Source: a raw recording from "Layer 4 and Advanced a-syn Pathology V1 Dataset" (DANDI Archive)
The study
Alpha-synuclein preformed fibrils, which seed Lewy-like aggregates, were injected into mouse primary visual cortex (V1), and neuronal calcium was imaged there in vivo: layer 4 at 3-6 months after injection, and another mouse line at a later stage.

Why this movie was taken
It is one of many runs collected to follow V1 activity. Live Scnn1a-Cre:GCaMP8s mouse 1805, 5 months after injection; the file does not say whether it got fibrils or was a control. This is a spontaneous activity run; no stimulus times are given. Two-photon imaging of GCaMP8s, a calcium indicator mainly in layer 4 excitatory neurons, brighter when they fire; it does not label aggregates. Left: fluorescence, fixed contrast. Right: same field, dF/F above each pixel's 30th percentile in this clip, black 0% to white +68%, extra smoothing, dim pixels damped; fine speckle is noise, embossed edges are tissue motion. The clip covers 0-59.6 s, 150 frames 0.4 s apart, each averaging 4 raw frames (10 Hz), an excerpt (raw frames 145-744 of 3000). Brief events are blurred. Frames were rigidly aligned (largest shift 4 px); bleaching was not corrected. Scale not recorded; the picture may be rotated or mirrored. Nobody chose it for its content; it may be uneventful.

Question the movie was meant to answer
What spontaneous calcium activity, if any, do the labelled V1 neurons show during this minute, where and when, and how far is it shared between cells?

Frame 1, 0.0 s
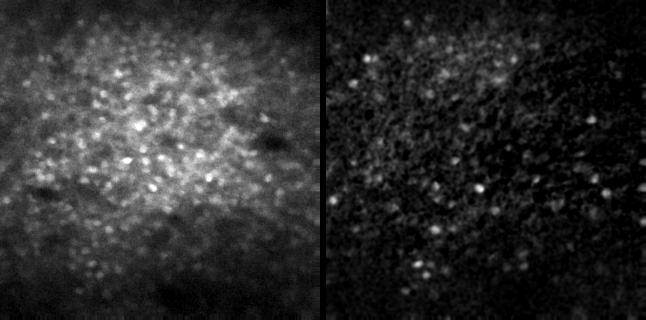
The tissue is primary visual cortex of a living mouse, where layer 4 excitatory neurons receive thalamic input, excite one another locally and pass the signal on to the upper layers. Scnn1a-Cre directs GCaMP8s mainly to these cells: spikes open voltage-gated calcium channels, calcium binds the indicator, and fluorescence rises quickly, then fades over some hundreds of milliseconds. Many small, closely packed somata sit in a hazy mesh of labelled dendrites and axons, while the larger unlabelled gaps are probably blood vessels. Resting brightness mostly reflects indicator level and optical access, so the dimmer margins need not be quieter.

The run asks how these neurons fire without a timed stimulus, and whether they fire alone or together. Aggregates are unlabelled and this mouse's treatment is unknown, so nothing here can be assigned to alpha-synuclein.

At the start the network is sparsely active. A few dozen scattered somata at most stand above their own baselines, one in the central field strongly, with a small cluster lit near one margin, while most labelled neighbours stay near rest. A faint, diffuse rise on one side of the labelled patch may be shared neuropil activity, though slight tissue movement or focus drift could also produce it.

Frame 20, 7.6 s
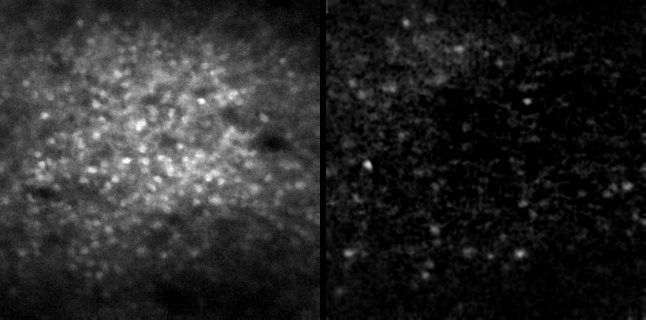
The layer 4 population keeps firing sparsely, with the active set turning over within seconds. The central cell that was strongly lit at the start fades within about a second, as expected once spiking stops and calcium is cleared. Other cells stay active much longer: a neuron at the patch's flank is bright by 4.0 s and still bright at 7.6 s, probably through repeated spiking, since one GCaMP8s transient should have decayed. The marginal cluster also persists, one member peaking around 4 s, and is weak by 7.6 s. Its neighbours may share input, but their peaks do not coincide.

Over this, a diffuse signal rises across much of the patch from 1.2 to 2.0 s and is nearly gone by 4.4 s. It returns on one side at 5.2 s, spreads over most of the field to a second peak at 6.0 s, as strong as the first, and recedes by 6.8 s. A neuron toward the large vessel fires strongly at 5.6-6.4 s and stays partly active afterwards. The smooth, one-sided start of the second rise favours shared neuropil activity, perhaps from arousal-linked or recurrent input; both rises have embossed edges near their peaks, so movement probably contributes. Neither recruits most somata strongly.

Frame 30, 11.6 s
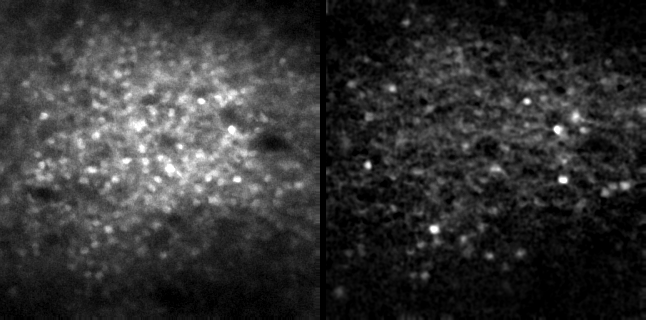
Layer 4 firing passes among small, scattered groups of neurons, with only loose overlap. By 8.4 s, two well-separated cells are bright together. One has newly risen inside a patch of diffuse signal near the edge of the labelled region; the other was already partly active and fires harder again, so their near-coincidence is not a joint start from rest. The first stays bright past 9.6 s and is at baseline by 10.8 s; the second peaks near 8.8 s, fades by 10.4 s, then rises again at 11.6 s. The persistent flank neuron fades by 8.8 s and reactivates by 10.4 s, supporting repeated bursts rather than a fixed bright spot.

Two adjacent cells at the opposite margin peak in sequence and are strong together at 10.4 s, perhaps through shared input. By 11.6 s, several cells beside a probable vessel and one distant neuron are active together, while most somata stay near rest.

The diffuse signal spreads from the edge over most of the patch at 9.2-10.0 s and is concentrated toward the centre by 10.8 s. This could be changing local input, but streaked texture at 11.6 s means movement contributes, so a travelling wave is not established.

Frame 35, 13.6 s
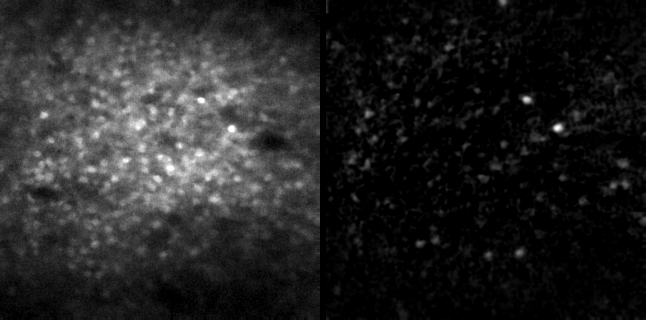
The layer 4 network moves from a broadly shared rise into a quieter state, while a few neurons keep firing. At 12.0 s the diffuse signal covers most of the labelled patch and is smoother than the streaked 11.6 s pattern, which strengthens the case for real neuropil activity: summed calcium in many dendrites and axons, probably driven by shared input. It subsides from 12.4 s and is nearly gone by 13.6 s, though tissue movement still adds texture at 13.2 s.

Individual cells do not simply follow it. The neuron beside the probable vessel peaks at 12.0 s and stays bright to 13.6 s, probably through continued spiking. Its neighbour weakens by 12.8 s, then recovers at 13.2 s as the neuropil falls, suggesting a new burst. Two other cells strong at 11.6 s fade over about a second, consistent with calcium clearance, while a neuron near one of them brightens briefly at 12.8 s. Shared input may therefore bias the population without setting each cell's timing.

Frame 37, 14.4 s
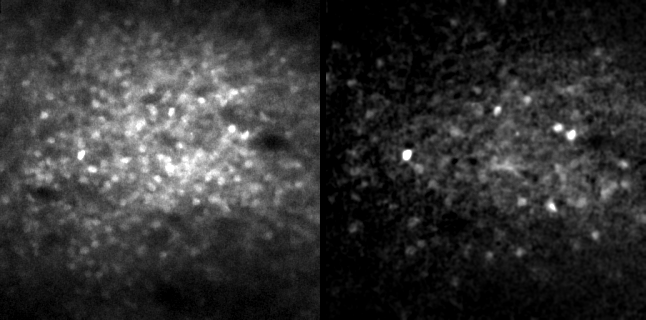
The layer 4 network leaves its quiet state within about half a second, entering another shared rise that recruits a new set of neurons. By 14.0 s diffuse signal returns on the side of the patch near the large probable vessel, and by 14.4 s it is stronger and reaches the centre, leaving the opposite flank darker. Its smoothness suggests real neuropil calcium from common thalamic or recurrent input, though the grainier 14.0 s texture could include some movement.

One neuron on that darker flank is already bright at 14.0 s and brighter at 14.4 s, so it fires without strong neuropil signal around it. Three others, faint at 14.0 s, are strong by 14.4 s, including one beside the neuron that has stayed active near the vessel. That older cell probably keeps spiking, whereas the other cell bright at 13.6 s fades, so the rise does not sustain every active neuron. Near-simultaneous onsets fit shared drive, but 0.4 s sampling cannot show who excites whom.

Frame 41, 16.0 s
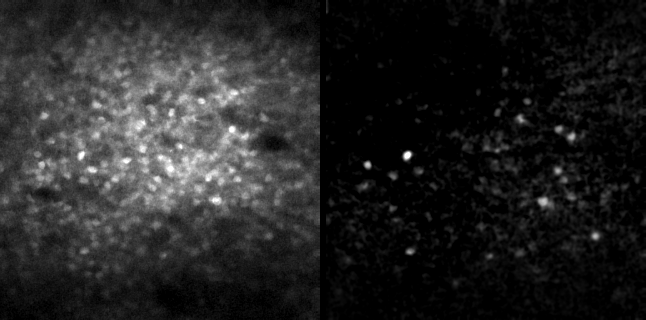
The layer 4 network's shared rise weakens, rebounds in full, then collapses, and the recruited neurons switch off at different times. The neuropil signal falls by 15.2 s, first toward the flank, returns at 15.6 s to at least its 14.4 s level and over a wider area, and is nearly gone at 16.0 s. Grainy texture and poorly aligned cell outlines at 14.8 s mean movement exaggerates part of this swing.

One central neuron has already dimmed sharply by 14.8 s, suggesting a brief burst, and it does not recover with the rebound. The two neighbours beside the vessel stay bright through 15.6 s, then weaken together, perhaps because common input wanes. The flank neuron remains bright throughout, and an outlying cell is strong from 14.8 to 15.6 s and weaker after, so both probably keep spiking through the swings in broad drive.

New cells join as others drop out: a small flank group appears at 15.6 s, with one member still clear at 16.0 s. As another neuron fades, a cell immediately beside it brightens by 16.0 s. That need not mean one excited the other, but this local turnover cannot be a field-wide optical change alone.

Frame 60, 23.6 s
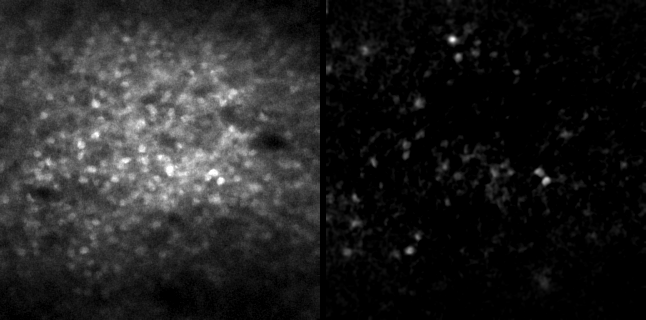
The layer 4 network falls almost silent, resumes sparse firing, then passes through another broad rise. At 17.2 s nearly every cell is near baseline except the flank neuron, which stays strong to 17.6 s and declines through 18.4 and 20.0 s, so its long firing bout outlasts the shared drive. From 16.8 to 18.0 s the field also dims by about a tenth, evenly out to its margins, so a brightness change may deepen this lull; cell outlines keep their contrast, which argues against focus loss. Two neurons beside the smaller probable vessel switch on within the lull, the first by 17.6 s, and a separate pair across the patch is active by 18.4 s. The vessel pair weakens by 20.0 s, while the other persists to 21.2 s, probably through repeated spiking.

At 21.2 s the diffuse signal extends even beyond the labelled patch. Summed neuropil calcium from common input is likely, though that reach allows some brightness or focus change. The neuron beside the large vessel fires again then and is weak by 22.4 s, whereas most somata barely join. Streaks at 22.4 s point to movement.

By 23.6 s the active set has changed again: two touching central neurons are bright together, possibly sharing input, and two others fire at a distant margin. One outlying cell seen at 16.0 s is active at 21.2 and 23.6 s but not 22.4 s, suggesting separate bursts.

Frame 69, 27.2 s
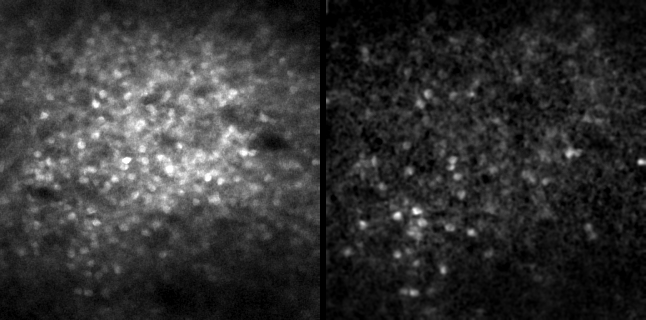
The layer 4 network moves activity from a few central neurons to a larger flank group, as another broad rise builds. The two touching neurons both weaken by 24.0 s, but only one is still clear at 24.8 s and it persists to 26.4 s, so any shared input does not hold them together. A nearby cell rises at 24.0 s, and by 24.8 s two close neighbours join it during a diffuse rise. They then diverge: the first fades over about a second, while one of the later pair stays bright to 26.4 s, probably through repeated spiking.

The diffuse signal is low again at 26.0 s, then spreads across the patch and beyond by 27.2 s. Several clustered flank neurons, mostly weak at 26.4 s, are now active together, with a pair beside the large vessel. Common thalamic or local recurrent input could explain this, though a small focus shift may help brighten that flank; their firing order is unresolved.

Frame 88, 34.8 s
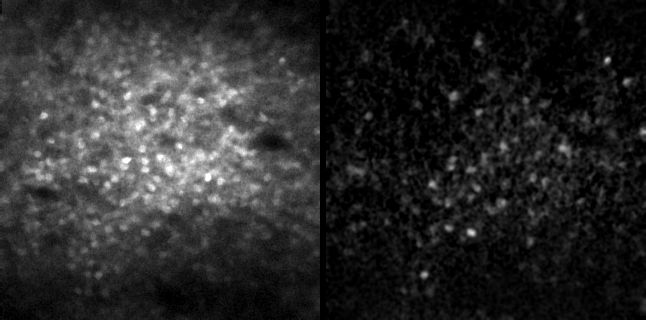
The layer 4 network drops its shared rise, enters a second, stronger one, and leaves a few neurons firing for seconds after it. The diffuse signal collapses at 27.6-28.0 s while a flank neuron stays bright. By 28.4 s it is back around the large vessel, and it peaks at 29.2 s, well above the earlier rise, with more somata active than at any time so far. Fluorescence gains about 25% near that vessel but only about 5% on the far upper flank, which favours regional neuropil activity over a uniform brightness change. Meanwhile the flank group thins to a few members, which argues against one input holding the whole population together.

By 29.6 s, as that signal wanes, two central neurons, a nearby cell and one near the margin are strongly active. The nearby cell is weaker by 31.2 s, when the neuropil is low and streaks show movement. The two central cells outlast it: one weakens by 32.4 s, the other only by 33.6 s, probably through repeated spiking. Shared drive may have helped start these bouts, but evidently isn't needed to sustain them.

Three scattered outlying neurons remain active from 31.2 to 34.8 s, through a moderate, smooth field-wide rise at 32.8 s and its decline. Another cell is bright at 33.6 s and weaker by 34.8 s, when faint neuropil signal returns centrally.

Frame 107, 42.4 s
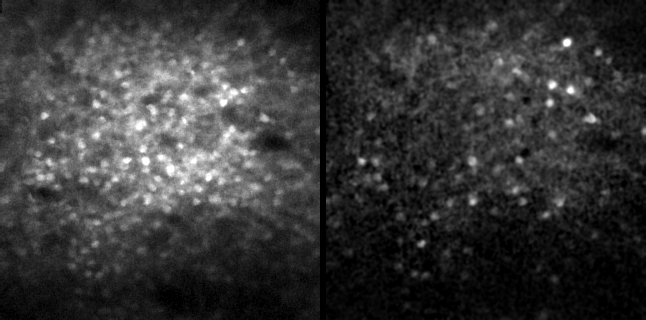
The layer 4 network quiets, then builds a compact group of neurons that outlasts repeated swings in the shared signal. Neuropil is near baseline at 37.2 s and lower still at 37.6 s, when only a few scattered cells fire. By 38.4 s a broad rise returns and recruits two close neighbours on the large-vessel side of the patch, together with a strongly active cell at the opposite flank.

At 40.0 s the diffuse signal has collapsed, yet the pair stays lit and a third cell beside it has joined. A further rise at 40.4-41.2 s recruits many more: about 20 somata stand clearly above their surroundings, including a row at the patch's lower edge, and most stay lit as the neuropil collapses again at 41.6 s. The trio remains active to 42.4 s, when neuropil rises once more and spreads beyond the patch. These cells probably keep spiking through local recurrent excitation or a common thalamic source, which this sampling cannot separate. The flank cell instead declines by 41.2 s, when another cell on its side and an outlier near the trio are active.

A lower central neuron bright from 36.0 to 38.4 s fades, and the cell touching it is strong from 40.4 to 41.2 s, so this is turnover rather than one cell re-firing. Streaks at 36.0 s indicate movement.

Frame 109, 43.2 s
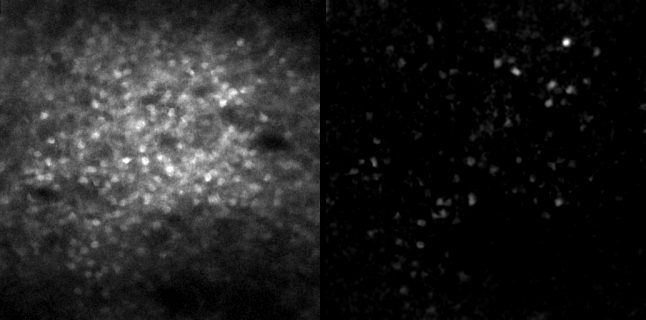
The layer 4 network drops out of its shared rise within about a second, and the compact trio weakens with it. The diffuse signal thins unevenly at 42.8 s, lasting longest around the trio, and is almost gone by 43.2 s. Waning common input and calcium clearance would produce this, but the streaks at 42.8 s and the loss even beyond the patch mean movement or a focus shift probably exaggerates it.

The three neighbours dim mainly by 42.8 s and remain weakly active at 43.2 s. They outlasted an earlier neuropil collapse, so this joint decline may mean that their own drive is now fading, though some of the dimming may be optical. The outlier near them stays strongly lit, probably through continued spiking.

Of two cells on the trio's central side, one had been active since about 40 s and simply holds its level, standing out more at 43.2 s as the background falls. The other brightened with the rise, peaks at 42.8 s and loses about half its signal by 43.2 s. One thus outlasts the shared drive and the other follows it, so even here the population does not fall silent together.

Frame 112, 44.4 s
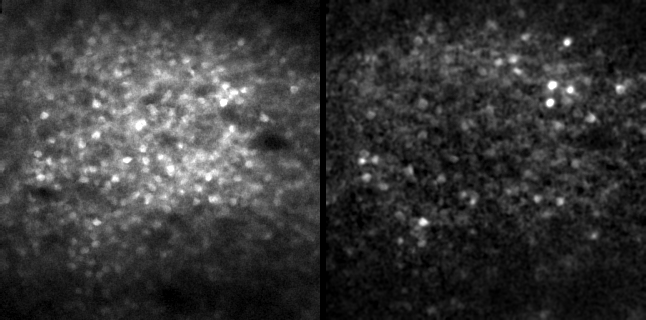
The layer 4 network re-enters a shared rise, and the compact trio re-fires before that rise is established. One member is already bright at 43.6 s while the neuropil is still low, a second is strong by 44.0 s, and the third follows by 44.4 s. The earlier joint dimming was therefore a brief dip, partly optical perhaps, rather than a lasting loss of drive. Renewed firing in these neighbours, together with the outlier that stays lit throughout, suggests local recurrent excitation or a shared thalamic source. The staggered peaks do not show who excites whom.

Diffuse signal appears at 44.0 s and spreads beyond the patch by 44.4 s. Summed neuropil calcium is likely, but its grainy texture and reach allow some focus change.

Other neurons join: a small group on the opposite flank and a cell beyond the trio brighten by 44.0 s, and a lower-margin cell is strong by 44.4 s. On the trio's central side, one neuron weakens as its neighbour brightens, so turnover continues.

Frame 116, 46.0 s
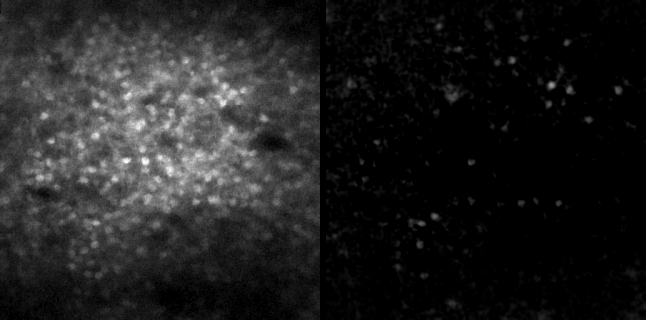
The layer 4 network holds its shared rise for about a second before the neuropil falls, with the compact trio fading in steps. Diffuse signal is strongest on the large-vessel side at 44.8 s, then by 45.6 s has receded mainly from the opposite side, so input may be waning unevenly. One trio member weakens by 45.2 s, while the other two stay strong and dim from 45.6 s, suggesting that each neuron stops spiking on its own schedule. The lower-margin cell drops sharply by 44.8 s and the flank group soon after. Two neighbours near the trio are strong together at 44.8 s, but one outlasts the other. A lower central neuron brightens at 45.6 s as the neuropil falls.

The near-blackout at 46.0 s is probably not neural silence: resting fluorescence also drops, and the brightest central soma loses its prominence, as if the tissue moved out of focus. The trio remains faintly visible, so its true activity there is uncertain.

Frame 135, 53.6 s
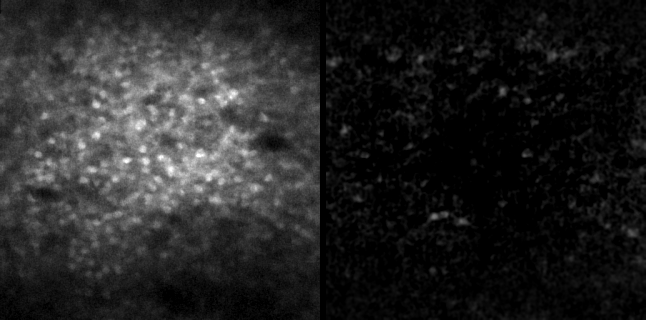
The layer 4 network stays in a low-drive state, with brief firing in a few neurons rather than another strong shared rise. Somata are blurred at 46.4 s and sharpen again by 47.2 s while the background stays low, so a brief focus shift probably deepened the start of this lull but does not explain the rest of it. At 47.2 s one trio member is strongly lit beside weaker neighbours, as in a new burst, and two separate central neurons are also active.

The trio dims by 48.4 s as faint diffuse signal gathers around it, and has largely faded by 49.6 s. A neuron beside the large vessel, weak at 48.4 s, then dominates at 49.6 s with a distant cell; it stays faintly active to 52.4 s, so a strong burst probably gives way to sparser spiking.

Weak diffuse signal is patchy, on the large-vessel side at 52.4 s, perhaps from local input. By 53.6 s few somata are active, and the streaked texture suggests movement.

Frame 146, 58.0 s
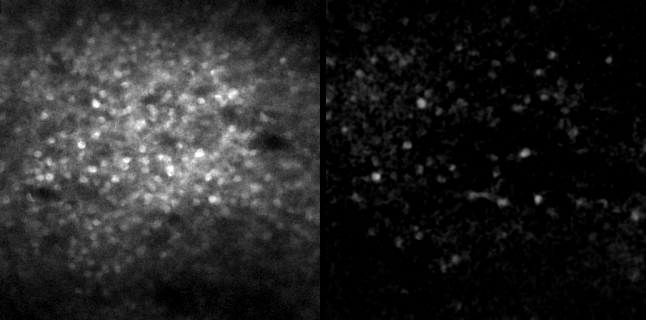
The layer 4 network breaks its low-drive state with strong firing in a few separated neurons, without a field-wide rise. Weak neuropil signal gathers on one side of the patch at 54.4 s. One of three neurons on the large-vessel side, faint then, is strongly lit by 54.8 s, and the other two join it by 55.2 s while their neighbours stay near rest. Common input to a selected few could group them, but the onsets are staggered by 0.4 s and chance is not excluded.

They then part company. The first to fire drops sharply by 56.0 s, as after a brief burst; the second weakens from 56.4 s, and the third stays strong to 56.4 s and is still visible at 58.0 s, probably through continued spiking. Two neighbours across the patch are clear by 56.4 s, but only one remains strong at 58.0 s.

Neuropil signal stays patchy, near the large-vessel flank at 56.0-56.4 s and on the opposite side by 57.2 s, which suggests local rather than global input. By 58.0 s more scattered somata are weakly active, including a brighter one near the smaller vessel, so participation widens again.

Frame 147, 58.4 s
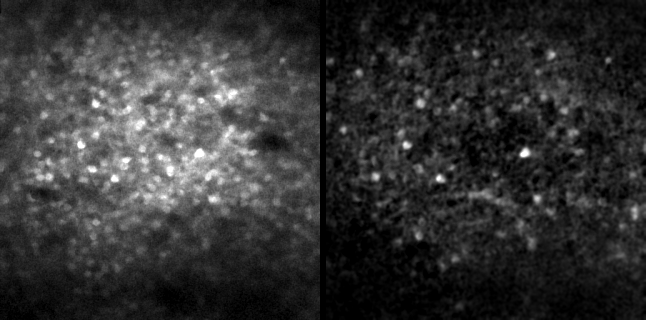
The layer 4 network widens its participation into another broad rise within 0.4 s, with a few neurons far outrunning it. One cell on the smaller-vessel side of the centre, barely above rest at 58.0 s, is strongly lit at 58.4 s. Two already active neurons, one central and one on that same side, brighten further. Their jumps greatly exceed the background change, so new spiking is likely, perhaps helped by common thalamic or recurrent input.

The response is selective: the bright neuron near the smaller vessel and two lower central cells stay lit but gain no more than the background around them, so the shared drive does not visibly add to their firing.

The diffuse signal now reaches beyond the patch but stays weakest at its centre. Neuropil calcium probably contributes, though the grainy texture and wide reach allow a brightness or focus change. A curved band low in the patch persists from 58.0 s; it could be active processes or tissue displacement.

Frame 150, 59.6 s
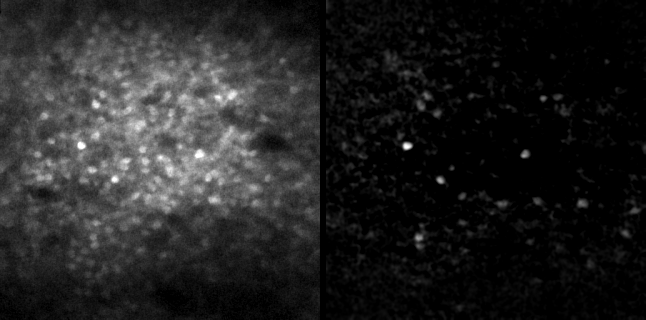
The layer 4 network ends the clip by leaving its shared rise, while three strongly active neurons follow separate schedules. The neuropil signal persists through 58.8 s, thins at 59.2 s and is nearly gone at 59.6 s. Waning common input and calcium clearance probably contribute, although cell outlines also lose contrast at 59.6 s, which allows a small focus change.

The central neuron stays bright to 59.2 s and drops sharply at 59.6 s, as after a burst. The lower of the two on the smaller-vessel side peaks near 58.8 s and then declines, with a close neighbour briefly joining at 59.2 s. The third is strongest at 59.2 s, against the falling background, and barely fades by 59.6 s, so it probably keeps spiking.

The curved band breaks into soma-sized spots, which favours a row of weakly active cells over processes, though displacement remains possible.

Across this minute, spontaneous firing is sparse and changes hands within seconds; broad rises recur, but only loosely align individual cells.

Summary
Layer 4 excitatory neurons in V1 combine thalamic input with local recurrent excitation. When they spike, calcium enters and GCaMP8s brightens. Over this minute, small, changing sets of neurons fired: of about 225 somata that were clearly active at some point, about 5% stood well above their surroundings at any moment and at most 11% (29.2 s). Some bursts faded within about a second, like the central cell lit at 0.0 s. Others lasted seconds, probably through repeated spiking: one flank neuron stayed bright from 14.0 s until it declined through 20.0 s.

Diffuse rises, probably largely summed calcium in dendrites and axons, recurred every few seconds until 45 s, peaking for instance at 6.0, 12.0, 14.4-15.6, 21.2, 27.2, 29.2, 38.4, 41.2, 42.4 and 44.8 s, with those at 29.2 and 44.8 s the strongest. They recruited only some cells, and different ones each time. Near-quiet followed at 4.4, 13.6, 16.4-18.0 (the deepest), 37.6, 43.2 and 46.0 s. A trio of neighbours assembled by 40.0 s and stayed active, with one brief dip, until it faded in steps from 45.2 s; one member was strong again at 47.2 s. Active cells then fell from about 13 to 5 at a time until the last broad rise at 58.4-58.8 s, which was nearly gone by 59.6 s.

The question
The movie answers this partly. Spontaneous activity is clear: isolated somata brighten far above their surroundings at 14.4, 34.8 and 59.6 s, scattered across the patch, and the active set changes between frames. Sharing is real but loose. The number of active cells fluctuates more than if each cell fired on its own schedule (standard deviation 5.3 against 3.2 with shuffled timing) and is higher during broad rises, yet the average correlation between two cells is only about 0.02. Some cells rise close together (14.4, 55.2 s) or as neighbours (40.0-45.6 s), but they usually stop separately.

How much of each broad rise is neural remains open. Strong unevenness (14.4, 29.2 s) favours neuropil, but streaks, an even dimming of the whole field at 16.8-18.0 s and blurring at 46.4 s show that movement, brightness or focus also act. Averaging to 0.4 s hides spike counts and fine firing order. Nothing here can be linked to alpha-synuclein.

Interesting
1. *Firing that outlasts the diffuse signal.* The flank neuron (14.0-20.0 s), the trio (40.0 s) and about 20 cells at 41.6 s stayed active after neuropil fell, and a trio member re-fired at 43.6 s before it rose. Local recurrent excitation or persistent thalamic input could sustain them. I am fairly sure of the persistence, unsure of the cause. Test: deconvolve the full 10 Hz run, then silence thalamic input.

2. *Handover between close neighbours.* As one cell faded, another beside it brightened (16.0, 41.2, 44.4 s). Chance explains this best: across the movie close neighbours are slightly positively correlated (about 0.03), and no rise at a delay follows as handover would predict. Confidence that neighbours compete is very low. Test: repeat on the full run with neuropil and movement corrected, then stimulate single cells.

3. *Uneven neuropil signal.* It favoured the large-vessel side at 14.0, 29.2 and 44.8 s and moved sides between 56.4 and 57.2 s. Regional input or arousal could drive it; confidence is moderate for unevenness, low for cause. In V1 neurons labelled with calcium-insensitive GFP, blood-flow effects at locomotion onset averaged about 1% (PMC12119086), far below the 10-25% rises here, but focus change is not excluded. Test: record pupil and running, image thalamic axons, and use a calcium-insensitive reference.

